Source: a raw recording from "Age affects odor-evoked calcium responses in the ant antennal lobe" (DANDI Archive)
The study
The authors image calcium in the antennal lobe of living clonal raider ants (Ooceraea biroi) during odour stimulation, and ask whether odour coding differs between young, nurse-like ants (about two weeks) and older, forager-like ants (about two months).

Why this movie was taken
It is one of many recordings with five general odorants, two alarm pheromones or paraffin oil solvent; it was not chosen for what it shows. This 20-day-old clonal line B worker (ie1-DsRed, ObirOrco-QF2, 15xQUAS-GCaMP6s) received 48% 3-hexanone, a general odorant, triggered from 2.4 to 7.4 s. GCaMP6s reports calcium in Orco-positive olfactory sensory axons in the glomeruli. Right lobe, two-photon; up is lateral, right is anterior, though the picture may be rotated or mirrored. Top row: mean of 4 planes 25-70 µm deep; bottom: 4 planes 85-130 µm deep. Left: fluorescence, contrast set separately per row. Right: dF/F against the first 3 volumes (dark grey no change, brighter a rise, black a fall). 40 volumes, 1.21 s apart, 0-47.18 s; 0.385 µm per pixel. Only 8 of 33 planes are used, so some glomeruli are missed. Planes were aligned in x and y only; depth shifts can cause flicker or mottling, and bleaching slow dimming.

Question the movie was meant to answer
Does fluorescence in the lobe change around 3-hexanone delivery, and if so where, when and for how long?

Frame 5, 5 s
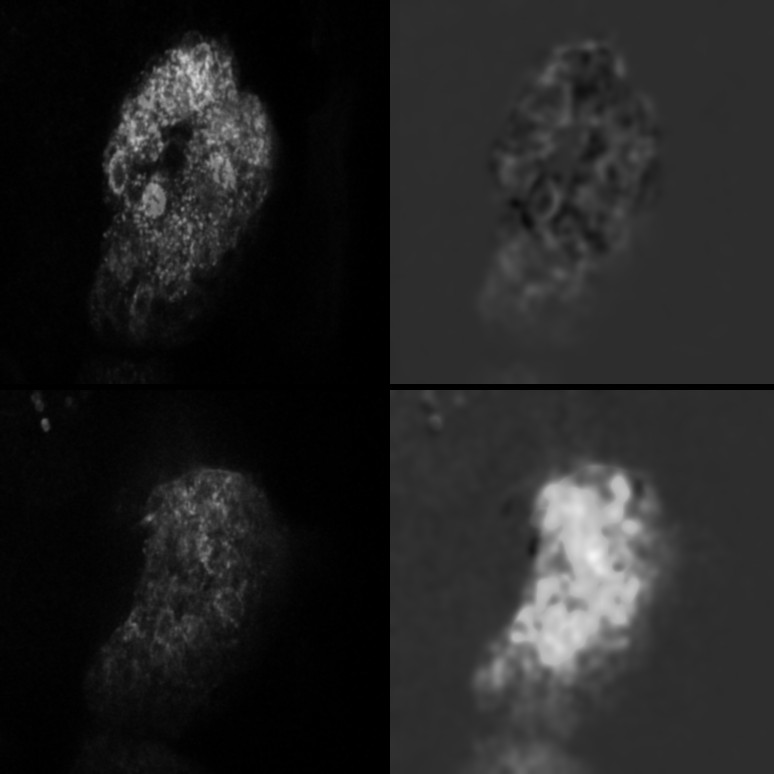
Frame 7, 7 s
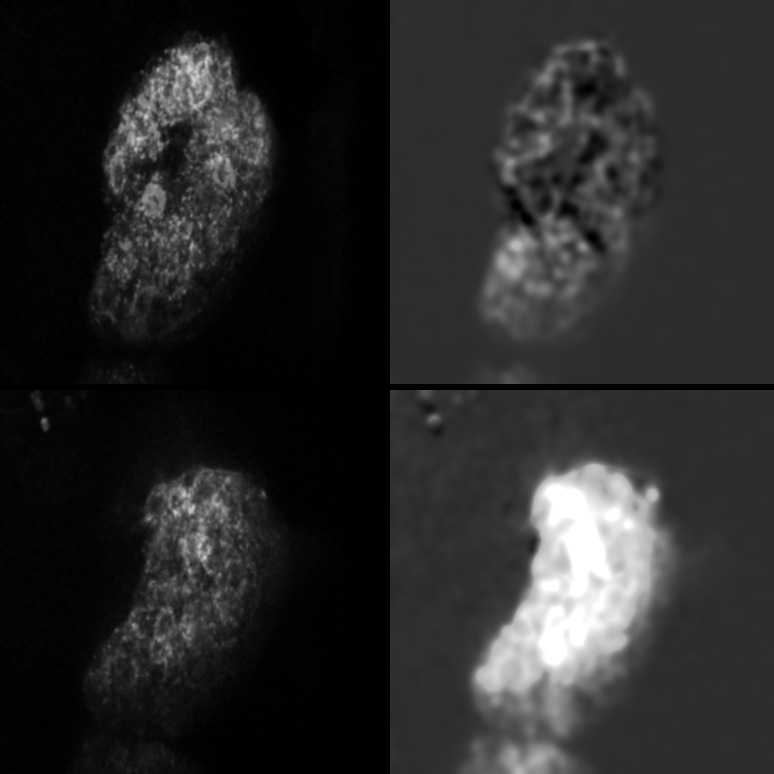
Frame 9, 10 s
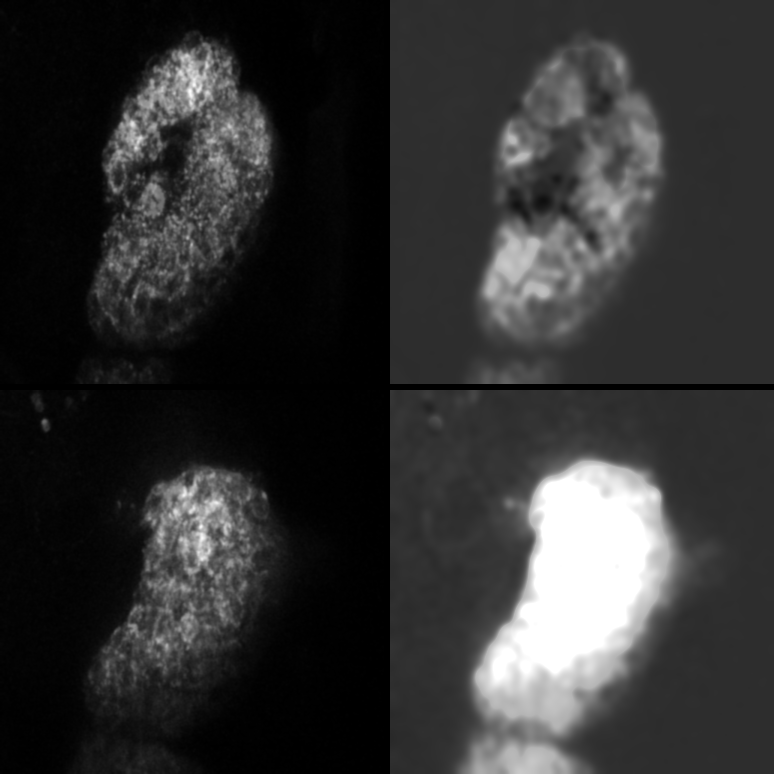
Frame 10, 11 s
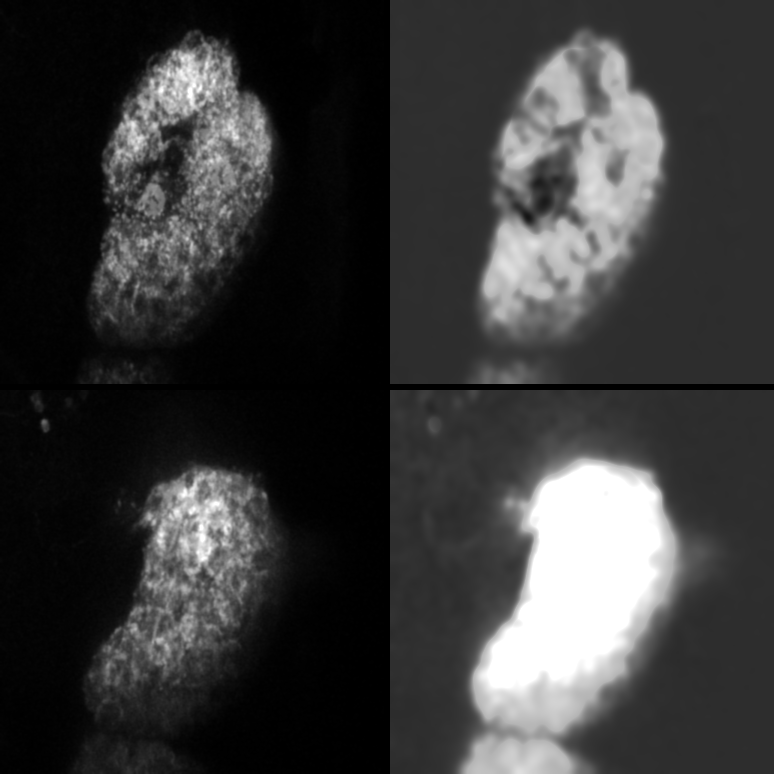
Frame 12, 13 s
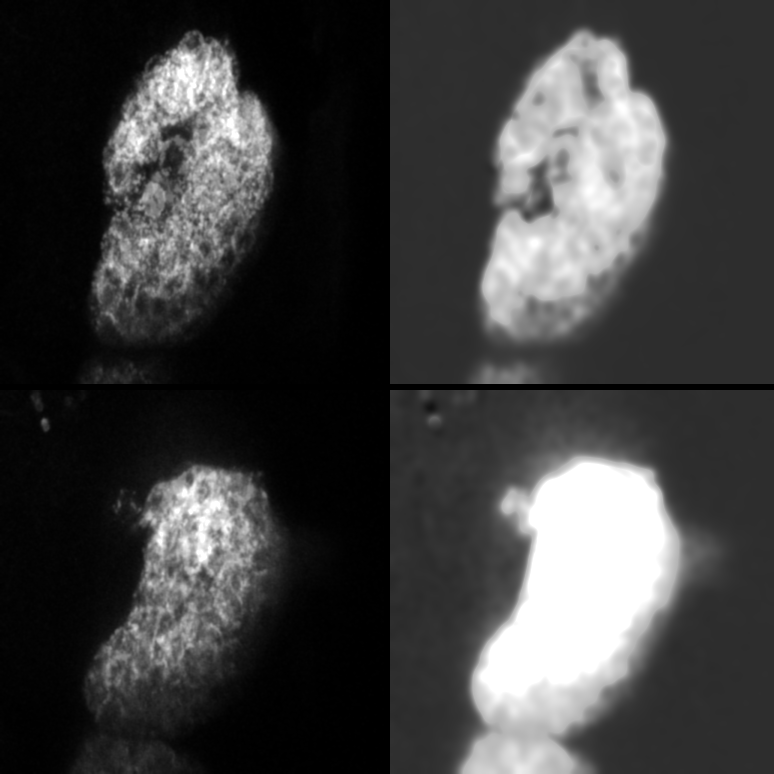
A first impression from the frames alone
Nearly lobe-wide sensory calcium rise that outlasts the odour by about 40 s. Frames: deep axons rise from about 3.6-4.8 s and keep climbing after the 7.4 s offset. Both depths are elevated by 11 s, and deep fluorescence peaks at about eight times rest at 15-16 s and is still about three times rest at 47 s. Established knowledge: each glomerulus collects axons sharing one receptor, so an odour normally gives a patterned map. Inference: very concentrated ketone may drive most receptors while it lingers. The size and tail in this trial also allow prolonged or regenerative depolarization, antidromic or lateral excitation, or slow calcium clearance. The notes report that this ant's other 3-hexanone trial was smaller and back to baseline by 47 s, so receptor tuning alone does not set the outcome.

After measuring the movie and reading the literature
Strong 3-hexanone lights nearly the whole lobe
A very strong puff of 3-hexanone raised calcium across almost the whole smell centre of a young ant for more than 40 seconds; the paper already reports such breadth, but in this one trial of four most of the rise came in a late step whose cause was not tested.

First, what could not be tested: odour at the antenna, antennal spiking, voltage, dose, single planes and trial order. Causes below are inferred.

The calcium rise itself is real and very large. In this 20-day ant the deep planes leave baseline at 4.8 s, peak at 8.3 times rest at 15.7 s and are 3.3 times rest at 47 s; shallow planes peak at 2.6 times rest. All 31 deep blocks and 98% of 45 shallow blocks exceed 1.5 times rest, but only 62% of shallow blocks stay 25% above rest at the end. Clipping and sideways drift are negligible. Fine structure changes, so some depth movement or swelling makes the late shallow map soft, but it cannot make both depths brighten this much.

It is odour-related. Solvent in the same ant gives a fall. Broad deep rises outlasting the trigger appear in 4 of 4 trials with 48% 3-hexanone, in three young ants, although the same ant's other trial is back to rest by 47 s. An old ant given an alarm pheromone shows almost nothing, but differs in both age and odour. The source paper says this odorant at this dose frequently produces very broad responses in young ants, so the headline is known. Its figures, which I could not see, may show part of the tail.

What the text does not describe is this trial's shape. Most of the rise, 70% deep and 91% shallow, comes after 7.4 s, in a step found in 111 of 130 deep and 171 of 187 shallow blocks. A lobe-wide step occurs in 1 of 4 trials. The same ant's other trial plateaus near 870 units while this one reaches 2710. Background and noise match between them, but the early rise was already 20-27% larger here, the resting level was lower and depth was probably not identical. That weakens the idea of a shared path that tips over a threshold.

A simpler cause is ahead. Methods describe a 3 s lag and a redirected air stream, so the true offset is uncertain. The medial structure beyond the gap takes the same step at the same time; if it is the opposite lobe, a shared stimulus change is the easiest account. In one other ant it steps without the right lobe, but at the picture edge. No in-plane wave crosses this lobe; a moderate gradient exists in another ant. Averaging four planes may sharpen or blur the step.

I conclude that concentrated 3-hexanone drives most of the imaged Orco axons, probably with lingering odour and slow clearance. Threshold-like recruitment in sensory neurons, proposed but not shown to be electrically coupled in another ant, is possible at about 12%.

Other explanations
1. Late threshold-like recruitment (dendritic gap junctions, ephaptic effects, potassium, axonal excitation), about 15%. For: near-synchronous step in 111/130 deep and 171/187 shallow blocks; divergence from a similar, not equal, early rise; in 16044328 the medial structure steps while the right lobe does not, though at the picture edge with a brightening control patch. Against: lobe-wide step in 1 of 4 trials; shared with the medial structure in main and 16039213; peaks graded across trials.
2. Second odour pulse, valve, antennal or airflow event, about 12%. For: lobe-wide step in only 1 of 4 trials, shared with medial structure. Against: partial step in 16039213. Not testable here.
3. Spreading depolarization, about 4%. For: shallow half-rise lags deep by 1.0-2.3 s in the three large trials. Against: no in-plane gradient in main (R2 0.01-0.04); recovery within tens of seconds. A gradient was found in 16039213 (R2 0.35-0.41), which may equally be sensitivity differences.
4. Depth jump, focus or scaling, about 1% as the main cause. Deep fine structure is stable through the step (frame-to-frame 0.93-0.97); shallow dips to 0.85, similar to a 0.82 dip before the rise that brought no step. Both depths brighten. It does contaminate the late shallow map.
5. Slow clearance alone: could explain the tail, not the late acceleration; about 3%.
Percentages are judgements.

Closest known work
Nearest: PMC11265976 (opened, source). Same odour, dose, age, lobe; reports the breadth. Left as new: only the tail across the lobe and the late step, the step in 1 of 4 trials.
PMC5960692 (opened): Drosophila sensory axons with 'prolonged' responses under photoionization-checked pulses; in most glomeruli excitation fell rapidly to baseline within 20 s; low dose.
PMC2841603 (opened): ant projection neurons, some peaks several hundred ms after offset, return over several seconds; second-order cells.
PMC6157317 (opened): carpenter ant sensilla with >100 neurons and proposed gap junctions; morphology and model, no functional proof.
PMC13733831 (abstract only): synchronous spontaneous events in both antennae near eclosion; pupal, not odour-driven.
PMC5579280 (not opened): locust spreading depolarization in cold.
PMC2656214 (not opened): concentration-dependent recruitment in larval Drosophila.

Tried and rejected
Clipping or scaling: rejected. In-plane drift: rejected. Depth jump causing the step: not supported by deep frame-to-frame structure; shallow result weaker. Averaging: each row is a mean of 4 planes 15 um apart from a volume scanned over 1.21 s. Averaging glomeruli of different latency could blur or merge two onsets into a step, and cannot resolve plane order; it cannot make the large rise. Planes could not be separated here. In-plane wave in main: none. Step by 12-px blocks: same detector finds few in trials without a visible step, though 20/113 deep in 16042117 and 47/137 shallow in 16039213. Carry-over: paraffin deep decline (tau about 19 s) correlates 0.62-0.66 with this ant's response maps, 0.40 with remaining brightness; a decaying earlier response or drift/bleaching, undecided. If carry-over occurs, baselines may be raised. First medial mask in main was empty, replaced by fixed boxes. Search for supersustained responses found no match.

